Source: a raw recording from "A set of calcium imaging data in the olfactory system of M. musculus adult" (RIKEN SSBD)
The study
In vivo two-photon GCaMP imaging of sensory neurons, their axon terminals in glomeruli, and mitral/tufted cells, comparing nasal airflow conditions and odors at several dilutions.

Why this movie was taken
One of many recordings across odors, dilutions and airflow modes; not chosen for what it shows, so it may be uneventful. Living adult mouse, olfactory bulb, mitral/tufted cells (dendrites in glomeruli, inferred); GCaMP variant not recorded. Odor valeraldehyde 1:100000 and artificial sniffs every 0.6 s are inferred from labels (sniffing also from the series' signals). Both panels show the same 509 x 24 µm strip, 0.66 µm per pixel, enlarged 3x. Top: lightly smoothed gray fluorescence, fixed contrast. Bottom: dF/F against the 41-46 s mean, 4 µm blur, offset not subtracted: black no change, red +30%, yellow +80%, white +150% or more, blue -25%, cyan -50%. 188 frames, 0.106 s apart, each the mean of 3 scans, covering 41.0-60.8 s of 315 s. Odor times are not recorded; the first of six onsets is inferred at about 48 s. No motion or bleaching correction. No structure is labelled.

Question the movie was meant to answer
Does fluorescence along the strip change with the periodic airflow or around the inferred odor onset, and if so where, when and in which direction?

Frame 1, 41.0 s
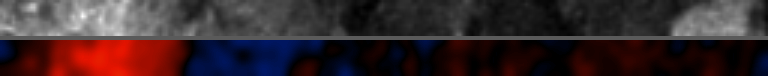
This strip most likely crosses several glomeruli of the mouse olfactory bulb. In each glomerulus, axons of sensory neurons sharing one odorant receptor release glutamate onto the apical dendritic tufts of mitral and tufted cells. Spikes and synaptic input raise calcium in those tufts, and GCaMP reports it with a lag, while periglomerular and short-axon cells can hold neighbouring glomeruli down. In other work, many sensory neurons also respond to the mechanical force of airflow, and artificial sniffing or steady airflow drove sensory axons in about half of glomeruli (PMC13116878). The experiment asks how that airflow rhythm, probably one artificial sniff every 0.6 s, combines with very dilute valeraldehyde.

Before the inferred odor onset, activity is already uneven. One domain about 90 µm wide, a glomerulus-like size, sits roughly 20-30% above its own baseline mean, while the adjoining neuropil is slightly below its mean and most of the strip is near zero. The rounded, brightly fluorescent compartment at the far end barely departs from baseline, so resting brightness, which also reflects expression and tuft density, does not predict activity. The raised domain may be caught at the peak of an airflow-locked cycle, but spontaneous bursting would look the same in one frame; only its recurrence can decide.

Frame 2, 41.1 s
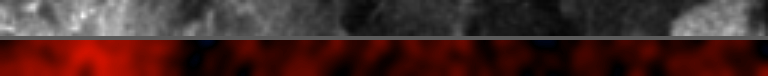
Activity becomes more even across the strip within about 0.1 s. The glomerulus-sized domain stays the most elevated region, but its peak signal falls modestly and its sharp flank softens. The adjoining neuropil rises from slightly below its mean to around or just above it, and the far bright compartment also gains a little.

A falling signal in the active tufts would fit calcium being cleared after a burst, with GCaMP lagging behind. The neighbour's recovery could mean that brief lateral inhibition is ending, or that its own tufts are receiving excitation slightly later; its dip was at least not a steady suppression. However, the small rise across such different compartments is also what slight tissue movement or a focus shift would give, since motion was not corrected. Two frames cannot establish a relationship to airflow: that needs the same sequence to recur about every 0.6 s.

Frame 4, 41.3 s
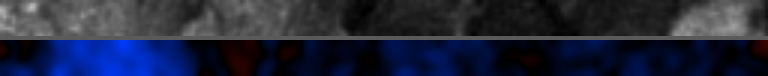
The glomerulus-like domain leaves its active phase within about 0.2 s: its signal drops through its own mean to nearly 20% below it. The adjoining neuropil does not fall with it. It rises to a brief peak as the first domain crosses its mean, and only then returns to near baseline. The far bright compartment also peaks at that later moment, then dips slightly.

Different timing in neighbouring regions favours tufts driven at different phases over a uniform movement or focus shift, though local displacement remains possible. The neighbour's delayed peak also fits later excitation, so release from inhibition is not needed to explain it. In the first domain, calcium is probably being cleared as input wanes, and this speed implies a fairly fast indicator. A value below the mean need not signify inhibition, because that mean includes active peaks. This could be the falling half of an airflow cycle, but no repeat has yet been seen.

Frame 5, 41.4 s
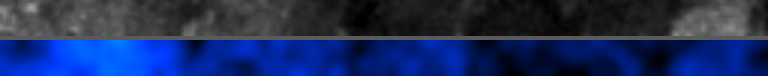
The strip now enters a shared low phase. The glomerulus-like domain falls by a further ten points, to roughly 30% below its mean, half the drop per frame seen just before, so its decline is slowing toward a floor. The adjoining neuropil, near its mean a moment ago, drops to about 10-20% below it, and the far bright compartment falls by a similar amount. Mitral/tufted tufts across these compartments are probably all losing calcium, with the first domain leading its neighbours by about 0.1 s and changing most.

That order fits a common excitatory drive that wanes everywhere but reaches glomeruli with different latency and strength, as might happen between airflow pulses. Because the neighbour falls too, it is not simply escaping inhibition as the first domain quiets. A small focus shift could also dim the whole strip together, although the structures show no obvious sideways displacement. A recovery in the same order would favour an airflow-locked cycle.

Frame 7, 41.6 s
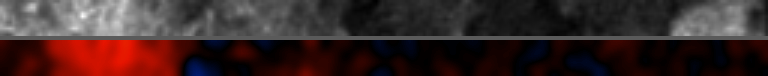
The glomerulus-like domain fires again, and it leads the recovery as it led the fall. Its GCaMP signal climbs from about 30% below its mean to near the mean in 0.1 s, then to roughly 25% above it by 41.6 s. The adjoining neuropil and far compartment are still low at that halfway point and return only to about baseline one frame later. A simple focus shift should not brighten one glomerulus while its neighbours stay dim, so a renewed calcium rise in its mitral/tufted tufts is more likely.

This state resembles that of 41.0 s, about 0.6 s earlier, giving the first repeat at the presumed sniff interval. Because it precedes the inferred odor onset, the drive is probably airflow itself, through mechanosensitive sensory neurons, or background odor carried by each sniff. One repeat cannot yet exclude spontaneous bursting. The earlier leads probably reflect stronger or earlier sensory input here, though inhibition could also delay the neighbours.

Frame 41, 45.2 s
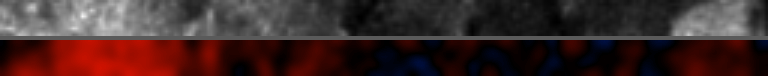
The glomerulus-like domain keeps a steady rhythm. Six presumed sniff intervals after 41.6 s it is again about 20-25% above its mean, after one more full cycle: a peak slightly above +30%, a decline over about 0.4 s to nearly 30% below the mean, then recovery within about 0.2 s. The fast rise probably reflects a near-synchronous volley of sensory input, and the slower fall calcium clearance and indicator decay.

The order recurs too. The adjoining neuropil peaks while the first domain is already falling, and stays clearly below its mean when that domain has recovered to about its own. Such repeatable, region-specific timing makes irregular spontaneous bursting unlikely and favours airflow-locked drive. Airflow was not recorded, but the tissue shows no cyclic sideways displacement that could produce the signal, and the rhythm is absent when the same strip is imaged under continuous airflow.

The response shows no clear adaptation over these cycles; small differences in peak or trough may come from sampling fewer than six frames per cycle. Mechanical and background-odor drive remain indistinguishable. This is the reference rhythm for judging the odor.

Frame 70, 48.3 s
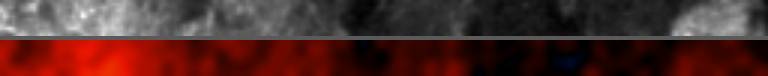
The airflow-like rhythm carries through the inferred odor onset without an obvious break in timing. In the leading domain, mitral/tufted tufts fall to about 30% below their mean at 48.0 s, then climb to about 35% above it by 48.2 s and stay near 25% at 48.3 s. The rise still outpaces the fall, as expected if a synchronous sensory volley drives calcium up and slower clearance brings it down.

This peak is barely above the highest earlier ones and follows an equally deep trough, so there is more swing at most, not a sustained calcium increase. Valeraldehyde could be strengthening the sniff-driven input, but one peak sampled coarsely cannot show that.

The neighbouring neuropil again follows, peaking at 47.7-47.8 s as the leader returns to its mean, and is lowest when the leader is already recovering. In this cycle the far compartment falls before that neighbour does, which suggests an intermediate phase of its own and argues against two simple groups.

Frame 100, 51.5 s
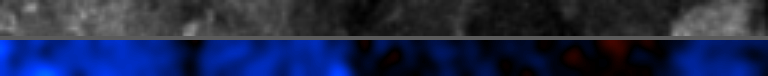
Valeraldehyde has most likely just driven several glomeruli strongly. At 48.6 s the neighbouring neuropil and the dim lobular tissue before the far compartment rise while the leader is still at its trough, reversing the usual order. By 48.8 s the neighbour reaches about +125%, the far compartment and opposite edge about +90-105%, and the lobular tissue more than +150%. A second peak follows at 49.5 s. The response has sharp glomerulus-like borders and covers about half the strip; smaller rises in the dim middle could include scattered light. Continuous airflow gives two peaks about equally spaced, so the doubling cannot be credited to sniffs; pulsed odor or a bulb rhythm would also fit.

The leader does not join in. Its two peaks during the surge shrink to about +15% and +8%, then recover above +30% at 50.0 s. Lateral inhibition, a weaker sensory input or interference between odor and mechanical drive in its receptors could do this.

An undershoot follows. The neighbour falls to nearly 30% below its mean at 50.4 s, and it, the edge and the far compartment lose their positive peaks through 51.5 s, while the lobular tissue settles without undershoot. Intrinsic after-hyperpolarization, inhibition or reduced sensory release remain candidates, so suppression here follows excitation of the same glomeruli.

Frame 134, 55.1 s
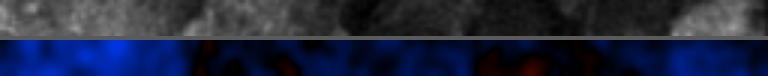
The neighbouring glomerular neuropil has regained much of its share of the rhythm. At nearly the same presumed sniff phase as at 51.5 s, the leading domain is again about 15% below its mean, but the adjoining neuropil has risen from about -15% to close to its mean. Its average over a cycle climbs in steps, from about -18% near 51.1 s to -10% around 52-54 s and -3% at the end. Over the last cycle it goes from about -22% to slightly above its mean, and the far compartment again slightly passes its own.

The leader still peaks near +30%, and the neighbour still reaches its trough and its peak about 0.1 s later, so airflow timing is preserved. Sensory drive to the leader therefore probably changed little, while the neighbours' mean calcium recovered. The slow return fits a fading aftermath of the odor-driven surge: waning after-hyperpolarization or inhibition, or sensory terminals recovering their release.

The selective state at 51.5 s was thus temporary, not a lasting shift. GCaMP in the tufts cannot say which mechanism ended. In other work on mitral/tufted dendrites, suppressed calcium was nearly always accompanied by reduced glutamate input (PMC8059884), which makes weaker excitation as plausible as inhibition.

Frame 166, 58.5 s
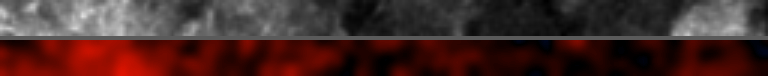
The glomeruli are back in a shared rhythm close to the pre-odor pattern, so the neighbours' recovery noted at 55.1 s has largely held. Over the latest cycle the leader's mitral/tufted tufts swing from about 30% above their mean to nearly 25% below it and back to about +25%. The adjoining neuropil falls to about -20% but again reaches about +10%, and the far bright compartment also rises just above its mean. The leader's different peaks are within what coarse sampling could give. The neighbour's peaks vary from about +3% to +10% and its average stays about 5% low in most cycles, which could be incomplete recovery or slow drift in brightness.

The leader's rise is sharply bounded: its core is already high while tissue on both flanks is near or below its mean, and about 0.1 s later the flanks climb as the core starts to decline. This fits sensory input arriving earlier in one glomerulus, probably set by its receptor type, better than a focus shift.

About 10 s after the inferred onset, the large odor excitation and the deep suppression after it are over; what remains is mainly the airflow rhythm.

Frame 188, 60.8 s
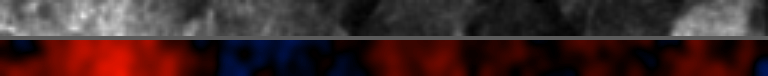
The leading glomerulus still follows the presumed sniff rhythm, while the adjoining neuropil's positive peaks vary from cycle to cycle. In the last cycle the leader's mitral/tufted tufts fall from about +20% to roughly -25% over 0.4 s, then return to about +20% within 0.2 s. The neighbour reaches only about +3% as the leader declines, after about +13% one cycle earlier. It then drops to about -20%, and is still there when the leader is already recovering. The far compartment and the dim tissue between still rise slightly above their means.

One weak peak about 12 s after the inferred onset is within the range of recent cycles, so it need not mean renewed suppression. Variable sensory input, variable inhibition or sampling fewer than six frames per cycle would each explain it. The rhythm's timing is unchanged, so airflow-locked, glomerulus-specific drive outlasts the odor response. The episode therefore ends without a lasting change in which glomerulus leads; whether the neighbour's slightly low average reflects the odor or slow drift cannot be told from one presentation.

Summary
Mitral/tufted tufts in this strip follow a calcium rhythm of 0.60 s, probably driven by sensory neurons at each artificial sniff. One glomerulus-like domain leads, swinging from about -30% to +20-35%, and the adjoining neuropil follows about 0.1 s later with smaller swings (about -15% to +15%). The rhythm is absent when the same strip is recorded under continuous airflow, and the tissue shows no cyclic sideways displacement, so airflow is its likely source.

From 48.6 to 49.8 s several glomeruli surge in two peaks 0.6 s apart: the neighbour to about +125%, the far compartment and opposite edge to about +90-105%, and the lobular tissue before the far compartment beyond +150%. The leader is spared, and its two sniff peaks shrink to about +15% and +8%. The neighbour, edge and far compartment then drop below their means. The neighbour is lowest (nearly -30%) at 50.4 s and recovers in steps until about 55 s.

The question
Yes to both. Fluorescence changes with the presumed airflow cycle throughout, most strongly in the leader and weakest in the dim middle and lobular tissue. Around the inferred odor onset, about half of the strip brightens far beyond any earlier cycle, with glomerulus-like borders, while the leader's airflow response falls and suppression follows in some responding compartments.

The size, pattern, sharp borders and lack of displacement argue against movement. The continuous-airflow recording shows a similar response and undershoot, which supports odor as the cause. Airflow and odor times were not recorded, the onset was itself inferred from such signals, and only one presentation is covered, so latency and repeatability remain open. The lobular peak is clipped by the display.

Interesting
1. The leader's airflow response shrinks during the odor, yet under continuous airflow the same domain rises to about +45% and +33%. Lateral inhibition, reduced sensory input, or odor and mechanical drive competing in the same receptors could explain this. I am fairly sure of the difference in these two recordings, not of its cause or repeatability. Imaging sensory terminals in both airflow modes, with and without GABA receptor block, would separate these.

2. The odor response has two peaks with periodic and with continuous airflow, 0.6-0.7 s apart. Sniff sampling alone therefore cannot explain the second peak; pulsed odor delivery or a bulb rhythm could. Periodic airflow does give a much larger response in the far compartment (+105% against +50%). A photoionization detector and varied pulse lengths would test this.

3. The strongest airflow rhythm and the strongest odor response sit in different places: the lobular tissue oscillates weakly but gains most. The order also reverses, since odor-driven compartments rise while the leader is still at its trough. I am confident of both here. Other odors and clean air would show whether this reflects receptor type. The undershoot also occurs without the rhythm, so it is more likely an aftermath of odor excitation than an effect of sniffing.

